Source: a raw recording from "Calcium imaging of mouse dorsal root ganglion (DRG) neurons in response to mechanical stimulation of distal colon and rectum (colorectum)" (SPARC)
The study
The authors image dorsal root ganglia (DRGs, T12 to S1) ex vivo, still connected to the mouse colorectum, to characterise how colorectal afferents respond to mechanical and chemical stimuli and where their cell bodies lie.

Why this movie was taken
It is one of many recordings made to survey ganglia. It shows the L2 DRG of mouse 20200828 (zymosan group; sex and age not given). VGLUT2 sensory neurons express GCaMP6f (brighter when calcium rises); widefield. The stimulus, inferred from the file name, is probably graded colorectal distension (steps from 15 to 60 mmHg); onset times are not recorded. Only a small share of a ganglion's neurons serve the colon. Left: fluorescence as deposited, reduced in size. Right: same field, aligned, each spot's rise over baseline relative to its surroundings (black none, white 6%), lightly smoothed in space and time; it hides field-wide changes, and focus shifts, movement or drifting debris can light it up. Rings or crescents there when tissue shifts are probably dust on the optics. One frame in 7 of 1225 was kept (175 frames), so brief events can be missed. No time stamps (complete recordings in this series last about 30 to 35 s); scale not recorded. It may be uneventful.

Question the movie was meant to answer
Do any neurons in this ganglion change calcium during the recording, and if so which, where and when?

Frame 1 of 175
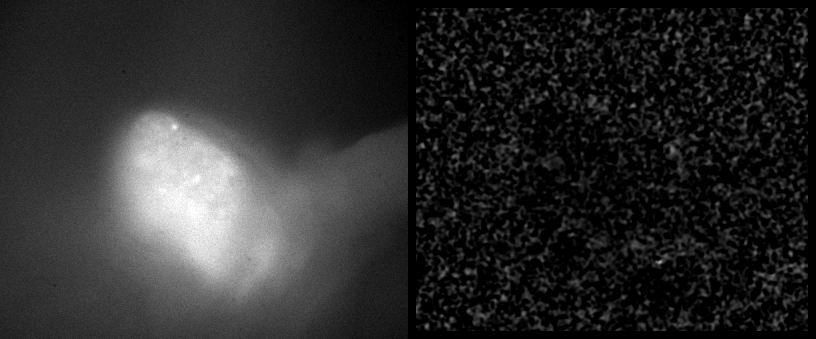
The L2 dorsal root ganglion holds the cell bodies of sensory neurons, each with one axon branch running to the periphery and another into the spinal cord. In colorectal afferents, stretch of the gut wall opens mechanically gated channels at the endings, and the resulting spikes travel toward the cord. Spikes that also invade the cell body open voltage-gated calcium channels there, so GCaMP6f should brighten within a fraction of a second and fade over about a second or more as calcium is pumped out or stored. The probable distension steps would test which VGLUT2 neurons receive such input; as few cells here serve the colon, most should stay silent whatever the gut does.

The ganglion now appears to be at rest. Its packed somata merge into a bright oval, because widefield collects light from cells above and below focus, and the paler band leaving one end is probably nerve or root. A few somata stand out, including a small bright one near the free margin, but steady brightness may reflect high GCaMP6f expression, resting calcium or poor cell health rather than firing. The change map shows mostly noise with no soma-sized rise; its one tiny bright fleck, near the nerve end, coincides with a dark speck and is more likely dust than a neuron.

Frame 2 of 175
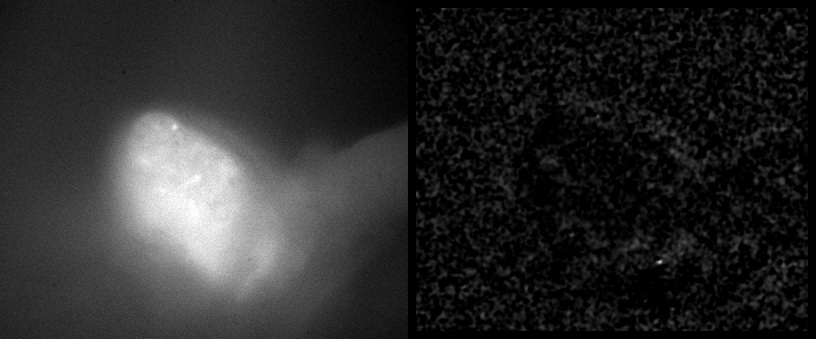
The neurons of this ganglion remain at rest, with no soma showing a calcium rise. A cell that had just fired a burst should light up as a compact, soma-sized spot, yet the change map holds only fine noise. That noise is fainter than before, which more likely reflects the smoothing over time than any change in the cells.

Very faint, diffuse haze now shows along the ganglion's nerve-facing margin and lower end, while its interior looks slightly darker. The tissue itself has not moved or lost focus since the first frame, so the haze was probably there already, hidden by coarser noise. Haze that follows edges fits tissue lying slightly off its average position better than neurons firing together. The tiny fleck near the nerve end persists in the same place, supporting the earlier reading of dust. The small bright soma at the free margin holds steady, so its brightness still says nothing about firing.

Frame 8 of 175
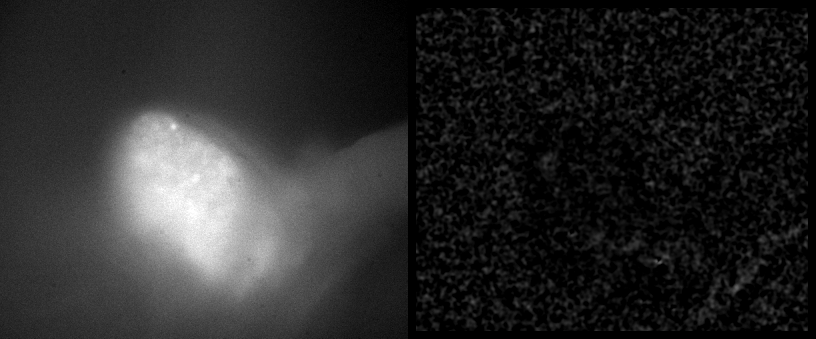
The ganglion's neurons still show no calcium rise over this interval, roughly a second if the recording lasts 30 to 35 s. No compact, soma-sized spot comes on and decays, though a brief or weak transient could have been missed.

The preparation, however, has just been pulled. After lying still, the whole ganglion begins to shift one kept frame ago and has now moved by a small fraction of a soma's width. A faint streak along the lower border of the nerve or root appears at the same moment, the haze at the ganglion's lower end weakens, and the fleck near the nerve end dims and changes shape, as fixed dust would when tissue moves behind it. Axons carry GCaMP6f too, but a streak along an edge that has just moved needs no axonal calcium.

The colorectum, distended by the first pressure step, is probably tugging on its nerves. In three other distension recordings of this series the tissue starts to shift at almost the same point, whereas in one shear-flow recording it never does. Any distension-driven spikes should therefore begin about now.

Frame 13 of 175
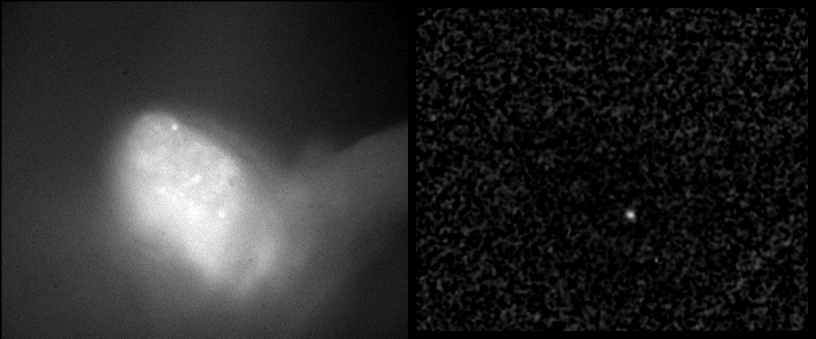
A single neuron has now begun to fire, the first convincing calcium rise in this ganglion. It lies inside the ganglion toward its nerve-facing side, where the raw fluorescence gains a compact bright soma that was indistinct before. Most of the rise comes between the last two kept frames, when the soma brightens by about 7% relative to its surroundings, so calcium climbed within roughly 0.2 to 0.4 s (if the recording lasts 30 to 35 s); smoothing over time makes the change map look more gradual. Spikes invading the soma and opening its voltage-gated calcium channels would produce such a rise, and its abruptness suggests a burst rather than a slow build-up.

The ganglion moves a little further at this time and then stays displaced, with the streak along the nerve border persisting as movement would leave it. Its neighbours, including the bright central somata and the small one at the free margin, stay flat, which argues against movement or refocusing as the cause of the neuron's rise. The cell brightens about a second after the shift began. If the shift marks a distension step, it may be a distension-sensitive afferent, but one such coincidence does not exclude spontaneous firing.

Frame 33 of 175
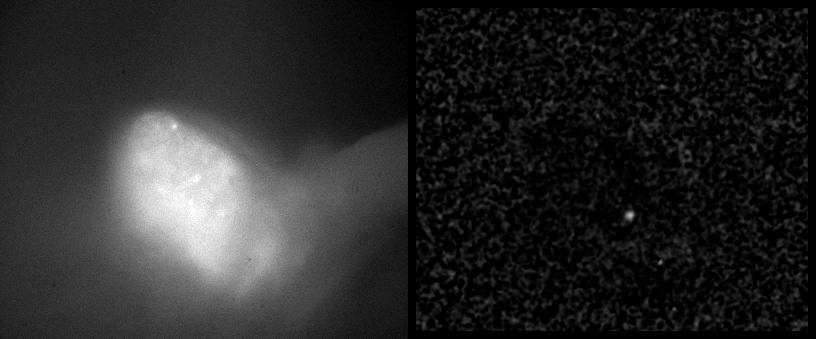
The neuron that began firing has passed its peak and is now losing calcium, while still above baseline. Its soma stays about 8% brighter than at rest for roughly 2.5 to 3 s (if the recording lasts 30 to 35 s), then falls to about 5% and blends back toward its neighbours. The change map clips at 6%, but the raw fluorescence is also nearly flat over this period, so the plateau is probably real rather than the cut-off top of a sharp peak.

GCaMP6f usually fades soon after a few spikes, so a signal this long suggests repeated firing that kept calcium entry ahead of pumping and storage. The decline would then mean that firing slowed or stopped.

The ganglion stays displaced for most of this interval and springs back to its resting position about one kept frame ago, after roughly 4 to 5 s. Steps of 5 s are the published protocol for this preparation (PMC6513768), so one distension step has probably just ended. The neuron began to lose calcium slightly before that release, so stretch ending cannot have started the fall; adaptation or the waning of a spontaneous burst remain. No second soma lights up.

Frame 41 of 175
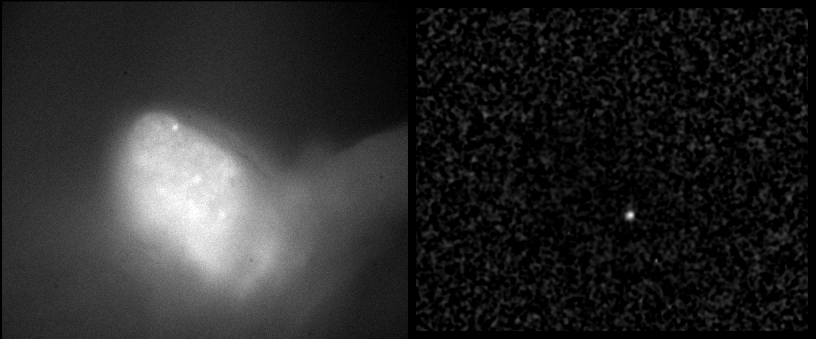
The active neuron is not returning to rest: its calcium dips no further than about 5% above baseline, then climbs again to about 6% over this interval of roughly 1.5 s (if the recording lasts 30 to 35 s). Its change-map signal strengthens over the last few kept frames as its soma stands out again from its neighbours in the raw fluorescence. The earlier decline was therefore not the start of a lasting recovery.

Renewed or faster firing has probably pushed calcium entry ahead of clearance again. Blur cannot account for the dip, because the silent central somata keep the same contrast throughout.

The ganglion lies in its resting position for most of the interval, then shifts again over the last two kept frames, in the same direction and by the same amount as before; the dust fleck dims with it. A second distension step has probably begun. The neuron's calcium starts to recover several kept frames before this second shift, so the new step cannot have triggered the rebound, although it may sustain it. Firing through the gap between steps fits a spontaneously active cell better than one driven only by held stretch. No other soma joins in.

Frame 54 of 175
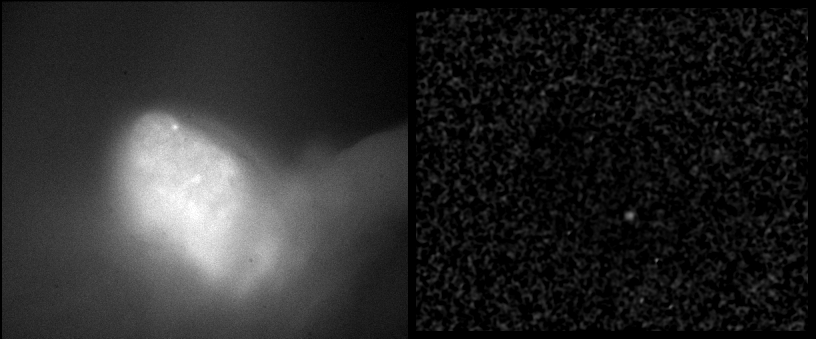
The active neuron is now losing calcium again. Its signal peaks at about 7.5% above rest during the first 0.7 s (if the recording lasts 30 to 35 s), then declines over about 1.6 s to roughly half that, a weak but still visible spot, while its soma fades back among its neighbours in the raw fluorescence. The silent central somata keep their contrast throughout, so blur does not explain the fall.

Firing has probably slowed or stopped, letting pumps and stores remove calcium faster than spikes bring it in. The gradual slope fits clearance after sustained activity, perhaps with a few late spikes.

The ganglion stays displaced for the whole interval, so the probable second distension step is still being held while the neuron quietens. Release of the stretch is therefore unlikely to be the cause; adaptation to held stretch, or the waning of a spontaneous bout, would both fit. No second soma responds, so the activity remains confined to this one cell.

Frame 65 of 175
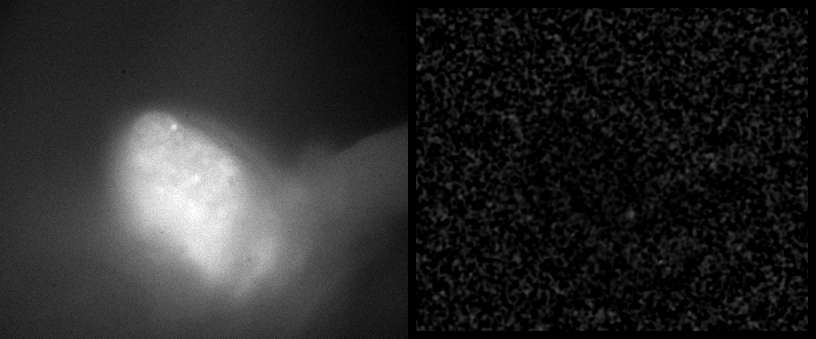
The active neuron's calcium is now much reduced, after a small rebound. Its soma brightens modestly for about 0.9 s (if the recording lasts 30 to 35 s), to about 5% above rest, then fades over roughly the next second to about 2%, leaving a barely visible trace. The earlier steady decline was therefore not the final recovery.

A few extra spikes could have briefly refilled the soma with calcium before firing slowed or stopped and clearance took over. The silent central somata keep the same contrast through the rebound and the fall, so neither is likely to come from movement or focus.

The ganglion remains displaced until the current frame, when it springs back, again after roughly 4 to 5 s. The probable second step has therefore just ended. The neuron began this last decline a few kept frames earlier, while the tissue was still displaced, so waning discharge comes first and release of stretch could at most have hastened its end. An adapting afferent or the tail of a spontaneous bout would both fit. No other soma shows a convincing rise.

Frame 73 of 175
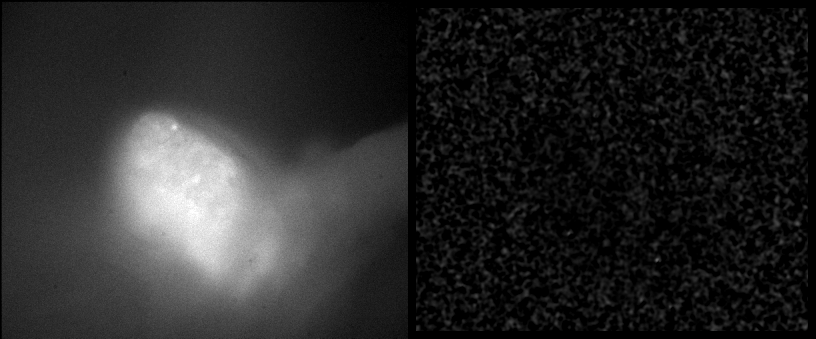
The active neuron has now nearly returned to baseline. The spot in the change map sinks almost into the noise, and only a trace of about 1.5%, under a fifth of its peak, remains in its soma. The silent central somata keep their contrast, so blur does not explain the loss. Firing has probably stopped or become too sparse to build up calcium, and pumps and stores have cleared most of the rest.

The main episode, from first rise to this trace, lasted roughly 10 s (if the recording lasts 30 to 35 s) with dips and rebounds. One short burst would have faded far sooner, so the cell probably fired repeatedly.

The ganglion rests at its starting position for about 1.5 s, then shifts again in the current frame, in the same direction and by a similar amount as before. It moves about 33 kept frames after the second shift, the same spacing as between the first two. That regularity fits a programmed series of distension steps and makes random gut movement unlikely. The third probable step has therefore only just begun, and the neuron has not yet answered it. No other soma rises.

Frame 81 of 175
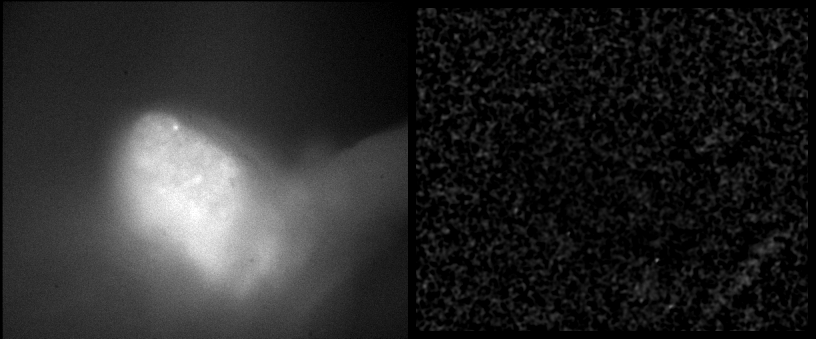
The neuron that had been active does not restart over roughly another 1.5 s (if the recording lasts 30 to 35 s). A trace of about 1 to 1.5% lingers at its soma, too weak to stand out in the raw fluorescence, while the silent central somata keep their contrast. Slow clearance or a few sparse spikes could leave such a trace, but a cell firing in bursts would have lit up again.

The ganglion stays displaced throughout, so the probable third distension step is being held. If pressure rises from step to step, an afferent that encodes it should now fire at least as strongly as before. This neuron's silence counts against that reading, unless it has desensitised.

A haze at the ganglion's lower end and a streak along the lower border of the nerve or root accompany the displacement. Axons firing together could brighten the nerve, but a signal hugging the edge of tissue that has just moved, with no responding soma, fits movement better.

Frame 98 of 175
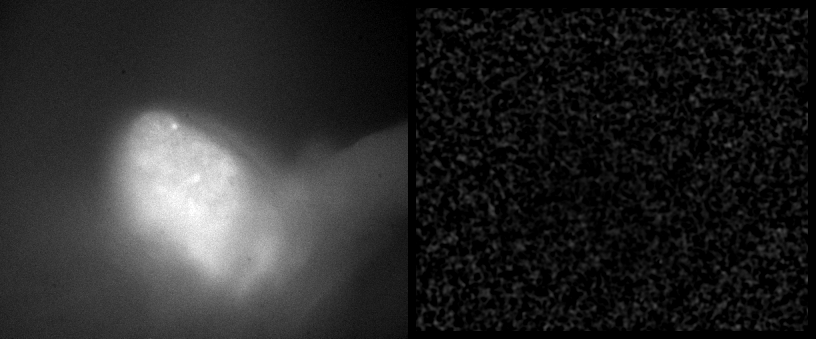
The ganglion's neurons stay quiet for roughly another 3 s (if the recording lasts 30 to 35 s), and the neuron that fired earlier does not restart. Its faint residual signal sinks to within about 1% of baseline, while the silent central somata keep their contrast. That is long enough for renewed bursts to have shown, so its firing has probably stopped rather than paused briefly, though sparse spikes could escape detection.

The ganglion stays displaced until the last kept frame, then returns abruptly to its resting position. The streak along the nerve's lower border, the haze at the ganglion's lower end and the dust fleck weaken together at that moment, which supports movement over axonal calcium. The displacement lasted roughly 4 to 5 s, as in the two earlier episodes, so a third distension step has probably come and gone without driving this neuron. Low- and high-threshold muscular afferents described in this preparation go on responding at the higher pressures (PMC6513768), so the cell behaves unlike either.

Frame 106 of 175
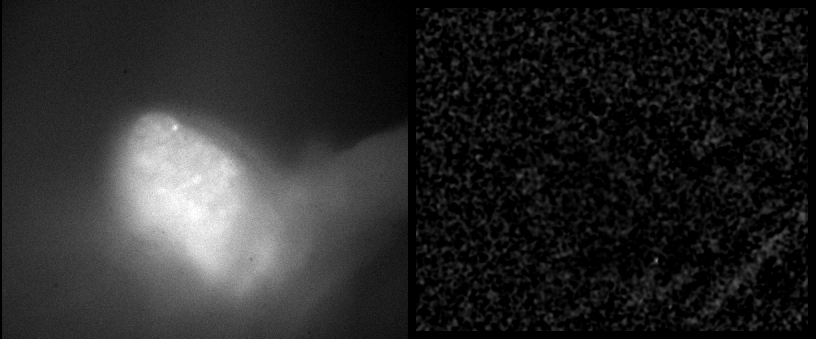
The ganglion's neurons stay silent for roughly another 1.5 s (if the recording lasts 30 to 35 s), including the one that fired earlier. No compact spot appears at its soma or any other, so nothing suggests that gut input or spontaneous firing has resumed, although sparse spikes could be missed.

The ganglion lies at rest for most of the interval, then shifts for a fourth time in the last two kept frames. The streak along the lower border of the nerve or root and the haze at the ganglion's lower end return with it. Axons firing together could also brighten quickly, but their calcium should not displace the tissue, so movement explains the streak. The shift comes about 33 kept frames after the third, as regularly as the earlier ones, so a fourth distension step has probably begun. The dust fleck near the nerve end changes as the tissue moves behind it.

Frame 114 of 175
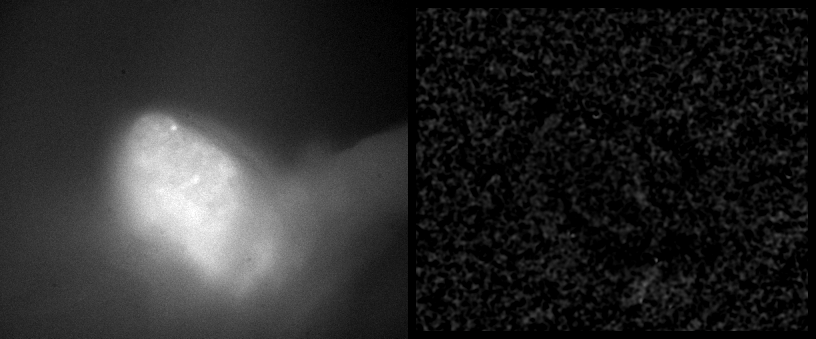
The ganglion's neurons show no clear new firing over roughly another 1.5 s (if the recording lasts 30 to 35 s), although the ganglion stays displaced and a fourth, probably the strongest, distension step is being held. The neuron that fired earlier remains within about 0.5% of baseline.

A faint patch appears partway through on the nerve-facing side. It is compact at first, then draws out along the margin and weakens. It lies some three soma widths from the neuron that fired, so it is not that cell restarting. The patch is no brighter than the haze at the ganglion's lower end, and no soma stands out there in the raw fluorescence, so slight tissue movement is more likely than a second responder.

The nerve or root gives the same impression. Its border streak strengthens briefly, fades, partly recovers and weakens by the current frame, while the haze at the lower end persists. The ganglion now lies displaced mainly along one direction, whereas earlier shifts also carried it sideways, so the pull on it has changed slightly. This flicker, with no responding soma, gives little support to an axonal volley.

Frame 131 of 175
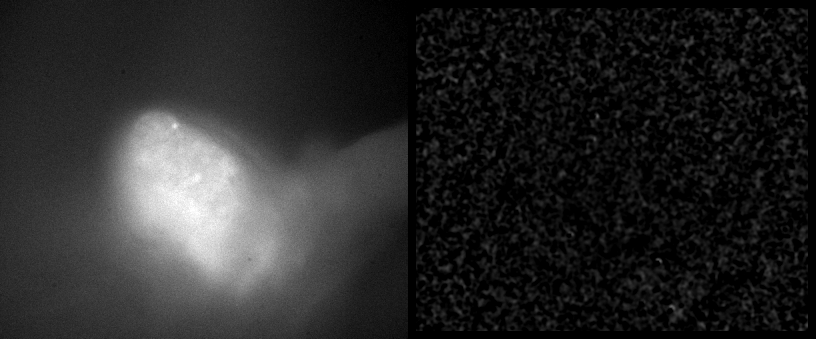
The ganglion's neurons remain silent for roughly another 3 s (if the recording lasts 30 to 35 s), and the one that fired earlier does not restart. The faint patch on the nerve-facing side lingers, at times as a streak along the margin, but never grows into a bright, compact soma. It then fades over the last few kept frames, together with the haze at the ganglion's lower end.

That shared loss helps decide between the two readings of the patch: a neuron clearing calcium should fade on its own schedule, whereas tissue movement would remove both at once. The ganglion does spring back at that moment, after roughly 4 to 5 s of displacement, and the dust fleck near the nerve end turns into a crescent, as expected when tissue shifts relative to fixed dust. The tissue settles close to its starting position, with a slight overshoot.

The probable fourth distension step has therefore ended. The neuron fired from about the first step through most of the second, yet stayed silent during the third and fourth. An afferent that encodes rising pressure should do the opposite, so distension alone explains its firing poorly. A few weak spikes remain possible.

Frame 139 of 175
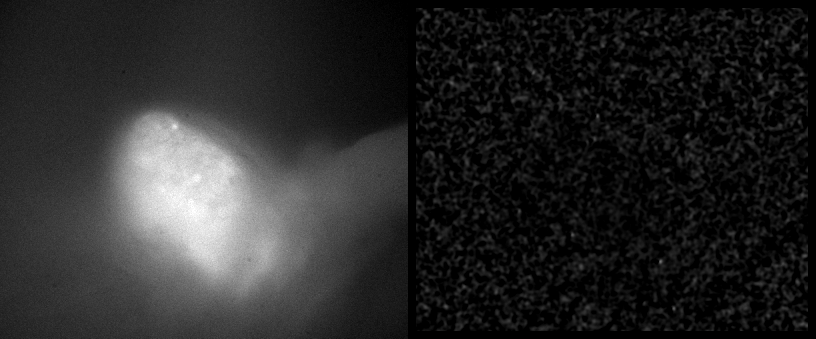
The ganglion's neurons stay silent for roughly another 1.5 s (if the recording lasts 30 to 35 s), and no soma-sized rise appears, including at the cell that fired earlier. That cell has shown no clear spot for about 12 s, at least as long as its whole active episode, and sparse spikes could still be missed.

The ganglion now lies still near its starting position. The faint patch on the nerve-facing side, the haze at the lower end and the nerve-border streak do not return, while the dust crescent shrinks back to a fleck. The colorectum is therefore probably no longer distended. With the stretch gone, an afferent would be expected to be quiet, so silence here says less about this neuron than its silence during the last two displacements. The absence of the patch in resting tissue also weakens the case that it was a neuron firing.

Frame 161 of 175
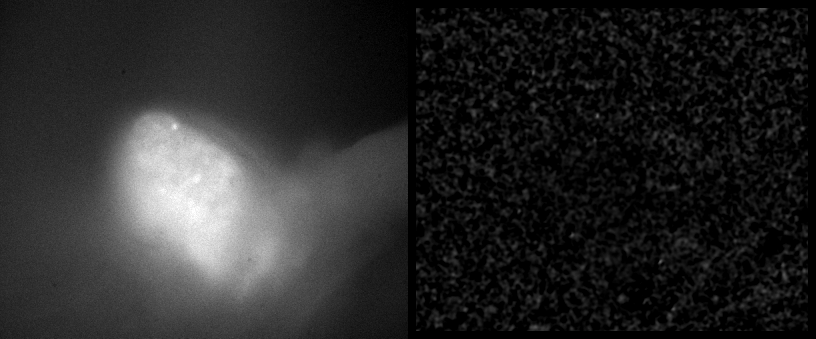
The ganglion's neurons stay silent for roughly another 4 s (if the recording lasts 30 to 35 s). The one that fired earlier has shown no clear spot for about 16 s, clearly longer than its active episode. No compact rise appears at its soma or any other, so neither renewed gut input nor spontaneous bursting is evident, though sparse spikes could be missed.

The ganglion lies still throughout. The fifth shift that the earlier regular spacing would predict, near the start of this interval, does not come, so the series of distension steps has probably finished at four. Along the lower border of the nerve or root, the border that brightened during the shifts, a band stays darker than its surroundings for the whole interval. Axons clearing calcium should return to baseline rather than stay below it, so the reversal fits tissue resting slightly beyond its starting position after the last release, and weakens the idea of an axonal volley.

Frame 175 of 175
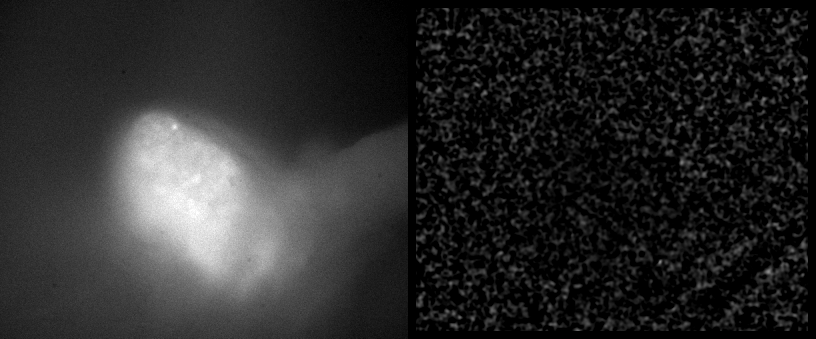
The ganglion's neurons end the recording silent. No soma-sized rise appears in the last 2.5 s or so (if the recording lasts 30 to 35 s), and the neuron that fired earlier has been without a clear spot for about 19 s. The coarser speckle in the current frame covers empty bath as well as tissue, so it is probably the smoothing running out of frames rather than cells brightening. The tissue stays still, and the dark band along the nerve's lower border persists with it.

Overall, this movie shows one convincing responder, on the ganglion's nerve-facing side, active early for roughly 10 s with dips and rebounds. Repeated spiking probably sustained that calcium. Four evenly spaced displacements of the tissue, each held for roughly 4 to 5 s, probably mark the distension steps. The neuron fires from about a second into the first, keeps going through the gap, quietens during the second and ignores the third and fourth. In a companion recording of the same ganglion, the same soma stays silent through all four displacements and fires only about 5 s after the last. Spontaneous firing, or input unrelated to distension, therefore fits better than a colorectal stretch response. Sparse spikes in other cells could have been missed.

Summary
Dorsal root ganglion neurons relay signals from peripheral tissues, including the colorectum, to the spinal cord. When spikes invade a soma, voltage-gated channels admit calcium and GCaMP6f brightens; pumps and stores then clear it.

Times assume a 30 to 35 s recording. The ganglion is quiet until about 2 to 2.5 s (frames 11–13), when one neuron inside its nerve-facing side brightens by about 8% relative to its surroundings. It holds that level for 2.5 to 3 s, dips to about 5% (frames 33–35), recovers to about 7.5% (frames 43–46), falls by half (frame 54), rebounds slightly (frames 57–61) and sinks to about 2% by frame 65. A faint trace lasts to about frame 81. Neighbouring somata keep their contrast throughout, so these ups and downs are probably real calcium changes sustained by repeated spiking. No other soma shows a convincing rise.

The tissue itself shifts four times, at about frames 7–31, 40–64, 73–97 and 105–129, each time for roughly 4 to 5 s and about 33 kept frames apart. Three other distension recordings of the series shift at nearly the same frames, a fourth shows later shifts of similar length, and a shear-flow recording shows none. The published protocol uses four 5-s steps (PMC6513768), so the shifts probably mark the distension steps. The streaks and haze at tissue edges follow them.

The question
Yes: one neuron on the nerve-facing side convincingly raises its calcium, from frames 11–13 to about frame 65, with a weak tail. A compact bright soma appears in the raw fluorescence at the same place while its neighbours stay flat, so movement is an unlikely cause. The faint patch on that side around frame 114 lies elsewhere, follows a tissue shift and is not a convincing second response.

Distension probably does not explain this firing. The neuron starts about a second into the first probable step, but it stays active in the gap, begins to recover before the second shift, quietens while that shift is held and ignores the third and fourth. Low-threshold muscular afferents in this preparation respond at all four pressures and high-threshold ones at the higher three (PMC6513768). In the companion recording of this ganglion, the same soma is silent through all four shifts and fires only about 5 s after the last. Spontaneous firing or another input fits better, and tracing studies find few or no colon neurons at L2 (PMC11263295). Pressure itself was not recorded, and sparse spikes, out-of-focus cells and field-wide changes could be missed.

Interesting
1. The neuron fires in a long, irregular bout in two recordings, each time without following the probable steps. It may be spontaneously active, perhaps sensitised by zymosan, or serve another tissue. I am confident that it is the same cell and that its calcium stayed raised; the cause is a guess. Recordings without distension, block of the peripheral nerve, and retrograde tracing from the colon would separate these.

2. Its first rise follows the first shift by about a second, yet the higher steps leave it silent. A rapidly desensitising afferent could do this once, but the companion recording makes chance likelier. Repeated distensions in shuffled order, with pressure logged, would test it.

3. Distension seems to tug the ganglion by a fraction of a soma's width, and that movement gives the missing stimulus times. The timing match across recordings makes this likely, but nothing records the pressure directly. Logging pressure alongside a calcium-insensitive reference fluorophore would confirm it and separate edge signals from axonal calcium.

